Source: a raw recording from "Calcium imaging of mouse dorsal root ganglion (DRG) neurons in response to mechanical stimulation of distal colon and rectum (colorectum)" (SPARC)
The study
The authors record mouse dorsal root ganglia (DRG, T12 to S1) kept connected ex vivo to the distal colon and rectum, to characterize which sensory neurons respond to mechanical and chemical stimuli there and where they lie.

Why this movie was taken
It is one of many recordings made ganglion by ganglion, not chosen for its content, and may be uneventful. It shows the S1 DRG of a male mouse, 25.8 weeks, saline group; VGLUT2 sensory neurons express the calcium sensor GCaMP6f (brighter when calcium rises). Only a small share of the neurons serve the colon. The stimulus, read from the file name, is probably graded distension (15 to 60 mmHg); onset times are not recorded. Widefield; 175 frames, one kept in 12, over about 35 s (timed from this mouse's other recordings), so brief events can be missed. Scale unknown. Top: fluorescence as deposited, reduced in size. Bottom: same field, aligned, showing each spot's rise over its baseline relative to its surroundings (black none, white 4%), lightly smoothed. It hides field-wide changes; focus shifts, movement or drifting debris can light it up, and rings or crescents during shifts are probably dust on the optics.

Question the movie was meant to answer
Do any neurons in this ganglion change their calcium signal during the recording, and if so, where and when?

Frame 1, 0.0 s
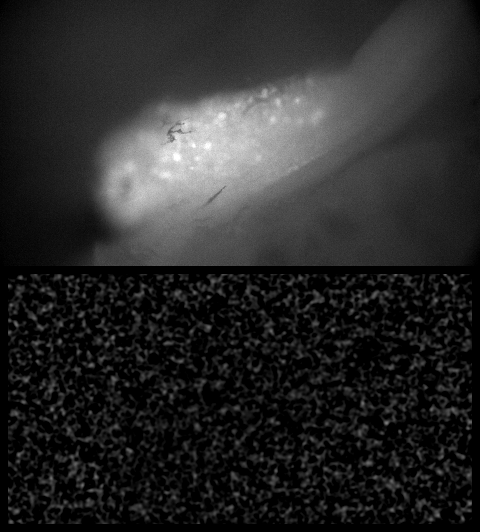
The S1 dorsal root ganglion holds the cell bodies of sensory neurons, each with one axon branch running to the periphery and another to the spinal cord. The colorectal afferents among them, known to be a small minority, have endings in the gut wall. When distension stretches the wall, mechanically gated channels depolarise these endings and spikes travel toward the cord. Spikes that invade the soma open voltage-gated calcium channels, and GCaMP6f reports the calcium that enters; in mouse DRG somata its signal follows single spikes at up to 4 Hz (PMC6513768), so it can rise and fall within a few tenths of a second. Graded pressure, if that is the stimulus here, would recruit low-threshold neurons first and high-threshold, probably nociceptive, ones later.

At this moment the ganglion looks quiet. A few dozen somata stand out across the ganglion body, many clustered along one margin, while the nerve or root leaving one end is dim and shows no distinct cell bodies. Those somata are bright at baseline, which may mean strong GCaMP6f expression, a shallow position or high resting calcium, and does not by itself show firing. The rise map has only fine-grained noise, inside and outside the ganglion alike, so no neuron is detectably above its baseline yet.

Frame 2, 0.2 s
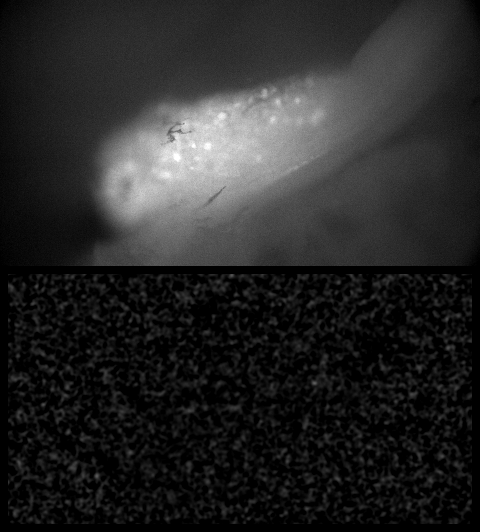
The ganglion stays quiet over these 0.2 s. The same somata stand out with unchanged brightness, and the rise map shows only fine grain, weaker than before, across the ganglion, its nerve or root and the empty bath alike. A neuron firing a train of spikes should instead light one soma and hold it over several frames; a single spike could come and go almost unseen, since GCaMP6f in DRG somata follows spikes a quarter of a second apart (PMC6513768).

One faint point, among the bright somata near the end where the nerve or root leaves, stands slightly above the grain. It could be the first calcium entering a single neuron, but it is close to the noise and seen in only one frame, so I would not call it a response unless it grows or lasts. The lack of clear activity fits a colon not yet distended, or afferents serving it that are few, below threshold or out of focus; the frames cannot separate these.

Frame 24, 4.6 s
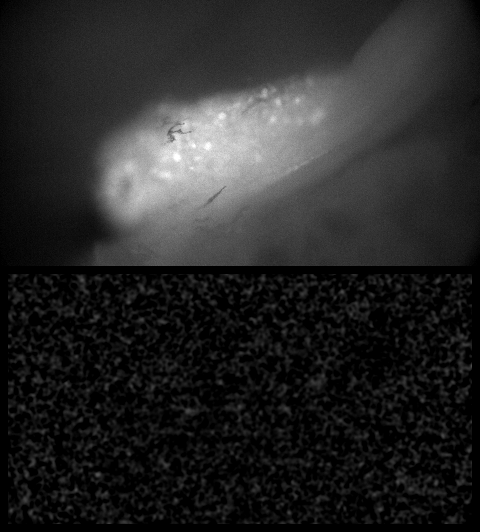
The ganglion remains quiet over these 4.4 s, and no neuron shows a calcium rise I would accept as a response. The point flagged at 0.2 s did not grow into a soma-sized transient. It belongs to a broad, faint excess over the blurred, bright somata near the nerve or root, strongest near 0.4 s at only about 1% above its surroundings, then swelling and sagging weakly and still just visible at 4.6 s. A second weak patch, beside the dark branched debris in the middle of the ganglion, stays near the same low level throughout.

Neither patch shows a clear rise and decay. The ganglion holds still to within a tiny fraction of a soma width, so tissue movement is not the reason. The patch by the debris also appears at the same place in the image in another recording of this ganglion, although the tissue there is shifted, so it is probably dust on the optics. Very weak firing in deep, out-of-focus neurons could give the other. A sustained afferent discharge in a well-focused neuron should have held its GCaMP6f signal up across several of these frames. Probably the distension has not begun, or it is not driving any neuron in view.

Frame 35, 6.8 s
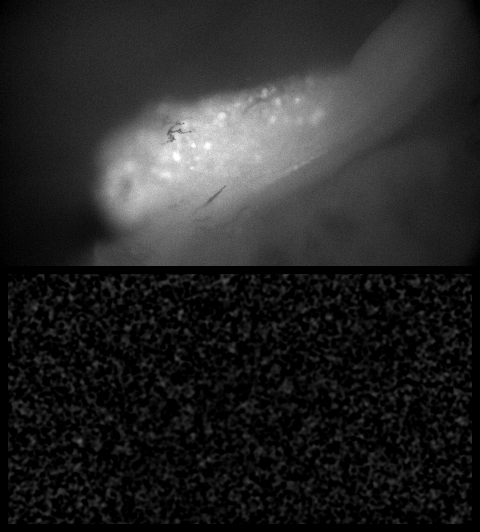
The ganglion stays quiet through these 2.2 s, and no sensory neuron shows a convincing calcium transient. The weak patch beside the mid-ganglion debris persists at under about 1% above its surroundings, visible at 5.0, 6.0 and 6.4 s and nearly lost in the grain by 6.8 s. The haze over the blurred somata near the nerve or root is clearest at 5.4 s and much weaker by 6.8 s.

The mid-ganglion patch stays at one place, so it is not pure noise, but it never builds or decays as GCaMP6f would after a burst of spikes, and its fixed position in the image in another recording makes dust the best explanation. The brightest speck at 6.8 s lies in the bath just beyond the ganglion's blunt end, where there are no neurons, which shows how high noise alone can reach. From about 6.6 s the ganglion begins to shift very slightly, by a few hundredths of a soma width, too little to say whether the gut is pulling on it. Nothing here indicates that colorectal afferents have been recruited.

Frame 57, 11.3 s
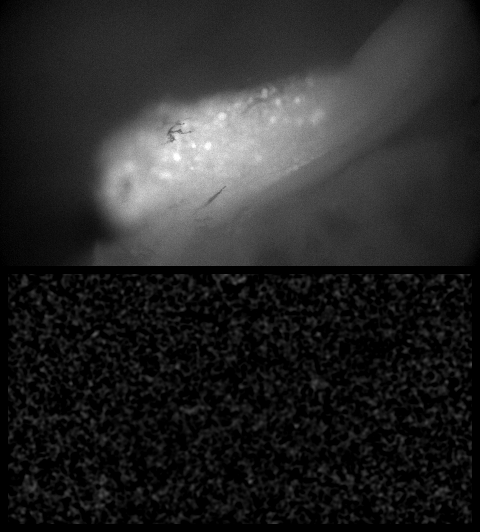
One small source just inside the ganglion's margin, opposite the edge lined with bright somata, begins to brighten, and it behaves like a neuron starting to fire. It is dark until about 7.4 s, faint but present from 7.6 to 9.1 s, clearest at about 9.7 s, when it is roughly 5% brighter than its surroundings were at rest, and has a second swell from 10.5 to 11.1 s before dropping by 11.3 s. A few spikes followed by short bursts would give such a ragged rise, because GCaMP6f follows spikes in DRG somata closely.

The source is about as wide as the smallest bright somata and sits one to two cell widths inside the thin bright border. Points on that border keep their contrast while it brightens, which argues against a focus change. The whole ganglion is also displaced very slightly from about 6.6 to 10.4 s and then returns; this may be the gut tugging on the nerve as it is distended, but the shift is far smaller than a soma and the source stays lit after the return. The haze over the blurred somata near the nerve or root is faintly present at 11.3 s. No group of neurons is recruited together.

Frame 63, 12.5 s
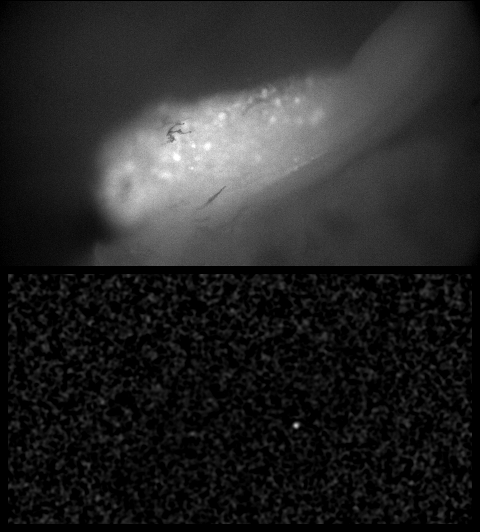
One sensory neuron begins a stronger discharge here, while the rest of the ganglion stays near baseline. The source just inside the margin opposite the soma-lined edge fades to near darkness at 11.5 to 11.7 s, returns by 11.9 s, is clear at 12.1 s and strong at 12.3 to 12.5 s, about 7% brighter than its surroundings were at rest. It is the site that lit from 7.6 to 11.3 s. A rise over a few tenths of a second that then holds is what GCaMP6f would show if repeated spikes kept calcium entering the soma.

The whole ganglion shifts between 12.1 and 12.3 s by a small part of a soma width, so the brightening starts just before or with the shift. Two things make movement a poor explanation: neighbouring border points keep their contrast, and in a separate recording of this same focal plane, during mucosal flow and with no such shift, the same spot also brightens and fades. The shift may mark the gut being distended, in which case the discharge could be a response to stretch; the same neuron's activity in the flow recording means ongoing firing is equally possible.

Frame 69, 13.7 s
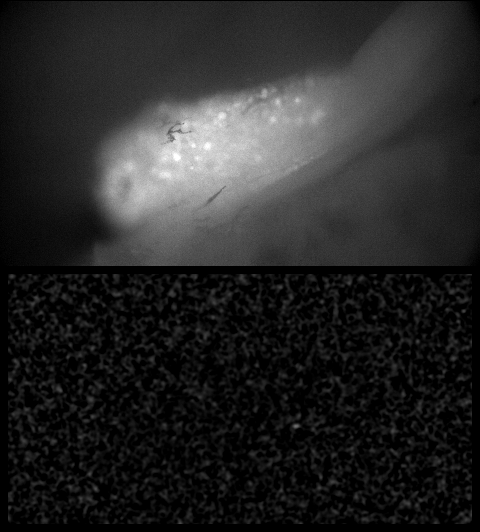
The neuron near the margin keeps its calcium signal up for about another second, then declines, while no other sensory neuron is clearly above baseline. The source opposite the soma-lined edge holds from 12.5 to about 13.3 s with small dips, is lower at 13.5 s, and by 13.7 s has lost nearly half of its plateau without going dark.

Repeated spikes could have balanced calcium entry against clearance to give this plateau, and slower firing would let the signal sag. The decline is spread over several tenths of a second, well within what GCaMP6f can follow in DRG somata, where it resolves spikes at up to 4 Hz (PMC6513768). The ganglion stays in its displaced position throughout and nearby border points keep their contrast, so neither movement nor focus accounts for the fall. If the displacement marks a held distension, the neuron's discharge weakens while the pressure is still on, as an adapting afferent would, though irregular ongoing firing could look the same. A single site, with no neighbours joining, gives no sign of wider afferent recruitment.

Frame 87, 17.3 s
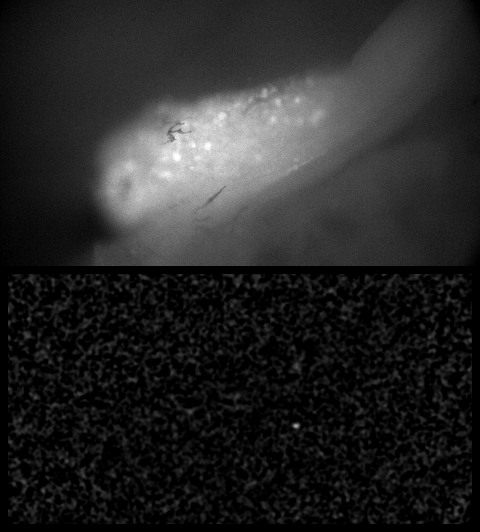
The neuron near the margin fires on and off, and two other sites rise weakly. Its signal sinks by 14.3 s, returns at 14.9 s, dips and swells to 15.9 s, is almost gone at 16.3 to 16.5 s, and is strong and compact again from 16.9 to 17.3 s. Short bursts of spikes, with calcium cleared between them, would give this pattern; its irregular spacing does not suit a pulsing flow.

The ganglion keeps its displaced position until about 17.0 s and then springs back. The source goes dark and lights again within that steady hold, and the border points beside it keep their contrast, so movement does not drive it. If the displacement marks a pressure step, it lasted about 5 s, the step length this kind of experiment has used (PMC6513768). A well-defined soma at the soma-lined edge also climbs slowly to nearly 1% above its surroundings by 16 s, and a soma-sized spot in mid-ganglion flashes faintly at 14.5 and 15.9 s. Both are weak here, but both sites change clearly in the separate flow recording, so they are probably neurons too.

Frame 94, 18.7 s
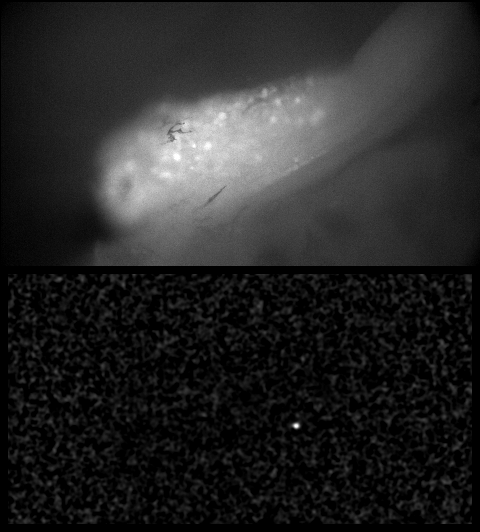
The neuron near the margin slows and then fires harder, with the rest of the ganglion near its previous level. Its signal roughly halves from 17.3 to 17.7 s, turns up by 17.9 s, and by 18.3 to 18.7 s is brighter than at any earlier moment in the movie. A new and denser train of spikes is probably driving calcium in faster than the soma clears it, and the rise over several tenths of a second suits GCaMP6f.

The climb begins while the ganglion lies almost in its original position; only at about 18.7 s is it displaced again, roughly twice as far as in the previous hold. Displacement therefore cannot have caused the brightening, and the border points beside the source look unchanged between 17.3 and 18.7 s. If the displacements mark pressure steps, this would be a higher one, and the neuron was already active when it arrived. The weak rise of the well-defined soma at the soma-lined edge persists, and no group of afferents joins.

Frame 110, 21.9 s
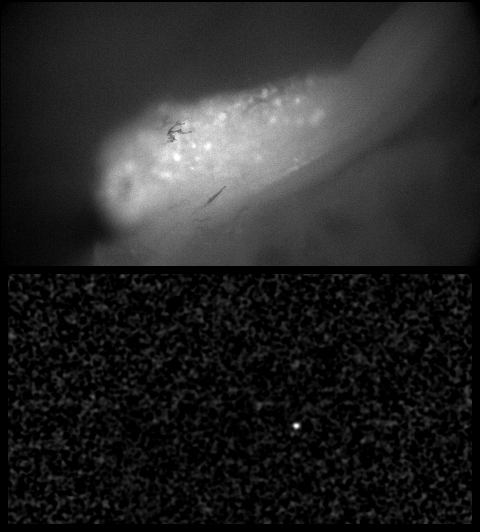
The neuron near the margin stays active in every sampled frame from 18.7 to 21.9 s, its longest and strongest episode so far. Its signal peaks at about 19.5 s, roughly 12% brighter than its surroundings were at rest, dips to a little over half at 20.1 s, peaks again at 21.3 s and is lower by 21.9 s. Sustained spiking, slowing once midway, would keep calcium entry ahead of clearance in this way. The ganglion is held displaced throughout, so this could be a tonic response to held pressure; the dip occurs within the hold, so the signal does not simply follow position. Points on the border beside it keep their contrast, which leaves focus an unlikely cause.

A second, weaker transient fills a soma-sized spot in mid-ganglion, more than a soma width from the nearest bright cell. It builds from about 18.9 s, peaks at 19.7 s at about 1.5% above its surroundings and is gone by 20.9 s, a course that suits a short burst in one dim or deep neuron. It is the spot that flashed at 14.5 and 15.9 s, several cell widths away from the steady patch by the debris. There is still no sign of wider recruitment.

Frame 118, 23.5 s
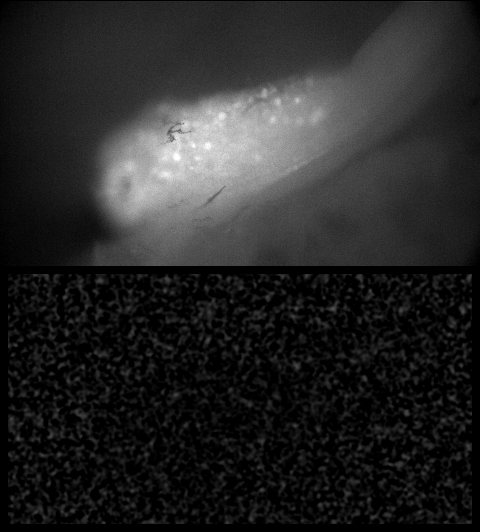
The neuron near the margin stops firing, and its calcium is cleared. Its signal is still strong at 21.9 s, lower at 22.1 s, down to about a third of its peak at 22.5 s, barely above the grain at 22.9 s and dark at 23.1 to 23.3 s. Spiking probably slowed from about 21.5 s and ceased near 22.5 s, with pumps and buffers then lowering calcium in the soma while GCaMP6f released it. A graded fall spread over nearly 1.5 s is what such a slowing would give.

The ganglion stays displaced through this decline and moves back only at about 23.5 s, after the source has gone dark, and the border beside it has the same contrast at 23.5 s as at 21.9 s. Movement and defocus therefore do not explain the shut-off. If the displacement marks held pressure, the neuron fell silent about half a second or more before the pressure was released, as adaptation or an unrelated pause would do. The well-defined soma at the soma-lined edge remains slightly raised, the mid-ganglion site gives one faint flash at 22.1 s, and no group of afferents is recruited.

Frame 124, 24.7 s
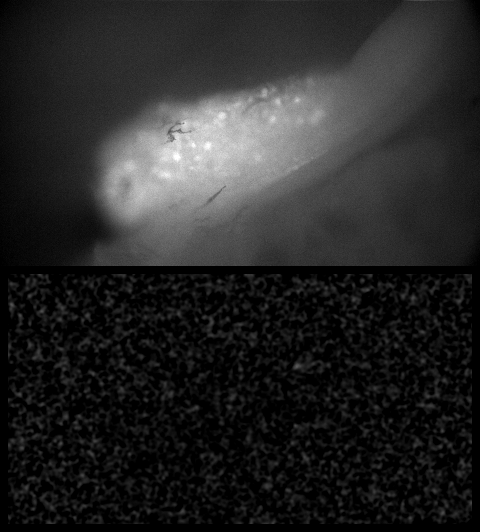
The neuron near the margin gives one short pulse just as the ganglion settles back to its earlier position. Its signal is near the grain at 23.5 s, rising at 23.7 s, strong at 23.9 and 24.1 s, then weakens through 24.3 and 24.5 s and is nearly gone at 24.7 s. A brief burst of spikes would let calcium in, and clearance would follow once firing stopped; a rise and fall of about half a second each is within the speed of GCaMP6f in DRG somata. If the return marks the release of pressure, the burst could be an off-response, but this neuron has also fired at other moments. The border points beside it keep their contrast, so passage through focus is unlikely.

The well-defined soma at the soma-lined edge, already slightly raised, swells a little further and is clearest at 24.5 to 24.7 s, looking somewhat elongated. That could be weak firing, but the change is small and close to the grain, and it does not amount to recruitment of a group.

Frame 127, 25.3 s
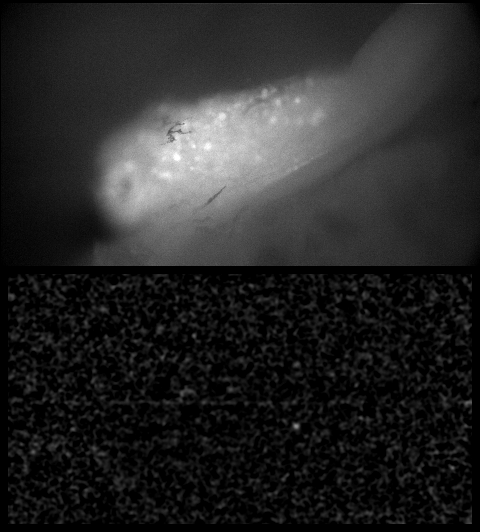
The neuron near the margin begins to fire again just as the whole ganglion is displaced once more, while no other sensory neuron shows a clear new calcium rise. Its signal is close to the grain at 24.7 and 24.9 s, faint at 25.1 s and a clear, compact spot at 25.3 s. The displacement comes at the same 25.1 s and is the largest so far, about half a soma width or less, after smaller ones at 12.1 and 18.7 s. Distension tugging on the nerve would produce such growing steps about 6.5 s apart, and it would stretch afferent endings at the same moment, so a response to pressure is plausible here, though it is a guess.

Movement alone is a poor explanation, because this spot has lit before without any displacement and gone dark while the tissue was held displaced. A faint horizontal streak and a weak arc beside the dark branched debris appear with the shift; they belong to the camera and to dust, and neither is shaped like a filling soma. No group of afferents is recruited.

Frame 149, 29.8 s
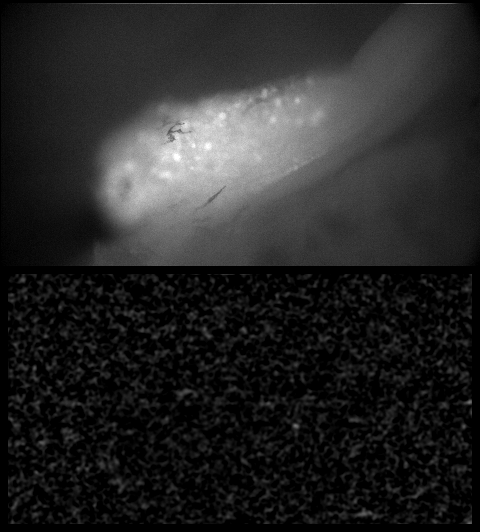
The neuron near the margin completes a short burst and then falls silent while the ganglion stays displaced. Its signal peaks at about 25.7 s, weakens through 26.1 s, is almost gone by 26.4 to 26.6 s and dark from 26.8 to 28.8 s; it flickers weakly at 29.0 to 29.2 s and is rising again at 29.8 s. A burst at the start of a hold followed by silence is how a rapidly adapting stretch-sensitive ending would fire, but a pause in irregular ongoing firing would look the same.

The ganglion keeps its largest displacement through the whole interval, steady to a few hundredths of a soma width, and the tissue detail beside the source is as sharp at 29.8 s as before. The source therefore turns off and on with neither position nor focus changing, which supports changing calcium. If this hold is the highest pressure, it drives this neuron less than the previous one did, so its firing does not grow simply with pressure. The mid-ganglion site gives one faint flash at 28.8 s. The faint arcs near the branched debris hold their shape for seconds without filling a soma, so they are probably dust offset by the shift. No group of afferents responds.

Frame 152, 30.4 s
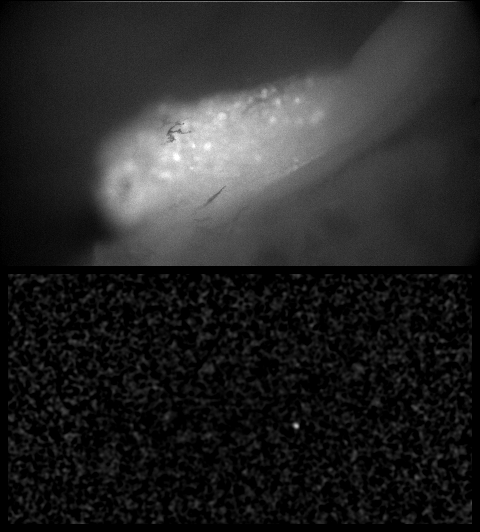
The neuron near the margin fires more strongly again, while every other sensory neuron stays at or near its previous level. Its signal is faint at 29.8 s, clearer at 30.0 and 30.2 s, and a strong, compact spot at 30.4 s, in the same place as before. Renewed spiking is probably letting calcium into the soma faster than it is cleared, and a climb over about 0.6 s suits GCaMP6f following a train of spikes.

The ganglion springs part of the way back at about 30.2 s, ending a hold of about 5 s. The neuron's signal was already rising before that, and tissue detail beside it is no sharper at 30.4 than at 29.8 s, so neither position nor focus sets its brightness. If the return marks the release of the last pressure step, this discharge straddles it. The faint arcs near the branched debris vanish with the shift, so they were indeed probably dust. No other afferent joins it.

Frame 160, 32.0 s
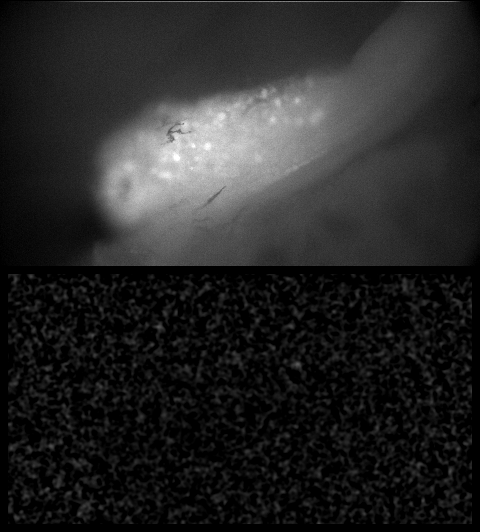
The neuron near the margin holds through another plateau and then stops, while a second neuron, a well-defined soma near the soma-lined edge, brightens weakly. The marginal signal stays strong from 30.4 to 31.2 s, is still present at 31.4 s, halves by 31.6 s and is in the grain by 31.8 s. Spiking probably ended near 31.3 s and calcium was cleared within about half a second, a speed GCaMP6f can report in DRG somata. The ganglion keeps one position throughout and the border beside the source is no less sharp at 32.0 s, so defocus is an unlikely cause.

The second soma had stayed slightly raised since about 14 s. It steps up from 30.8 s, is clearest around 31.2 to 31.4 s at a little over 1% above its surroundings, and is dimmer but still raised at 32.0 s. The increase fills the cell without a matching dark side, so displacement of a bright cell does not account for it, and this soma also changes slowly in the separate flow recording. A few added spikes, or a slow drift in its resting calcium, could produce it. No group of afferents is recruited.

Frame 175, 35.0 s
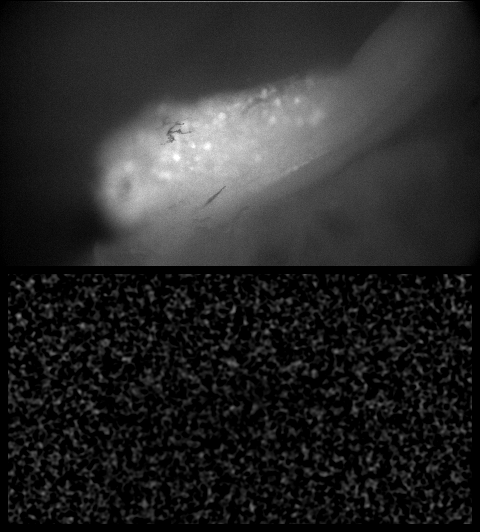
The sensory neurons end the recording near baseline. The neuron near the margin gives one last weak flash at 32.2 to 32.4 s and is dark from about 33.4 s, so it has stopped firing or is firing too weakly to detect. The ganglion stays where it settled at 30.2 s, with no further displacement, which would fit a stimulus that is over.

The well-defined soma near the soma-lined edge stays slightly raised, somewhat lower at 32.6 s, clearer at 33.0 and 33.4 s, weaker at 34.0 s, compact again at 34.6 s and hidden by the stronger grain at 35.0 s. This replaces the single rise and slow fade I described at 32.0 s. Sparse spikes adding small amounts of calcium could cause it, as could a slow change in resting calcium. The stronger grain at 35.0 s spans ganglion and bath alike, so it is noise, probably from less smoothing at the recording's end, and could hide a weak signal.

Across the movie, one neuron near the margin varies strongly and two other sites weakly. No group of afferents is detectably recruited, and because the marginal neuron also fires in a recording without displacement, its link to distension remains unproven.

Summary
DRG sensory neurons carry signals from peripheral tissues to the spinal cord. In a colorectal afferent, stretch of the gut wall opens mechanically gated channels; spikes that reach the soma let calcium in, and GCaMP6f brightens. Over these 35 s nearly all somata in view stayed at baseline, including most of the brightest. One small neuron just inside the margin opposite the soma-lined edge was dark until about 7.4 s and then fired on and off. It was active from 7.6 to 11.3 s, from 11.9 to about 16.1 s with dips, and from 16.7 to 22.7 s, with a brief slump near 17.7 s and peaks at 19.5 and 21.3 s about 12% above rest. Shorter episodes followed at 23.7 to 24.5 s, 25.1 to 26.4 s and 29.0 to 31.6 s, with a last weak flash at 32.3 s. A soma-sized spot in mid-ganglion flashed weakly, best at 19.7 s, and a well-defined soma at the soma-lined edge was slightly raised from about 14 s, most at 31.2 and 34.6 s.

The ganglion itself was displaced in growing steps at about 12.1 to 17.0, 18.7 to 23.5 and 25.1 to 30.1 s, with a very small one ending near 10.4 s. Their returns are about 6.5 s apart. This is probably the gut being distended in four steps, as the lab's 5-s steps from 15 to 60 mmHg would do (PMC6513768).

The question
Yes: one site changes strongly and two weakly. The marginal source is very probably a neuron. Border points a cell width or two away keep their contrast when it brightens, it goes dark while the ganglion is held still, and in a separate recording of the same focal plane, during mucosal flow and without displacement, the same spot also brightens and fades. Both weaker sites change in that recording too. Whether distension drives any of them is not settled. The marginal neuron is silent before the first displacement and almost silent after the last, but it also fires between steps, is quiet through much of the largest step, and is active in the flow recording. Weak, deep or brief events could be missed in the sampled frames, and the quiet of the rest does not show that they lack colonic input.

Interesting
The marginal neuron fires most during the third step and less during the fourth. Adaptation, or irregular ongoing firing that happened to peak then, could do this. My confidence that it is neuronal is high, and that it is a colorectal afferent low to moderate. Recorded pressure onsets, repeated step series and a long baseline without stimulus would test the link; spike block with lidocaine would confirm that spikes drive the signal.

Many brightly labelled somata never changed detectably. They may express much GCaMP6f, hold high resting calcium, or serve other organs. I am confident they stayed quiet here, but not why. High-potassium depolarisation would show whether they can respond, and retrograde tracing from the colon would show which ones serve it.

The ganglion's displacement may itself report the stimulus. It appears in two other recordings of graded distension, one from this mouse and one from another, and in neither of two flow recordings from this mouse. I am fairly confident in this reading; recording pressure and image position together would settle it.

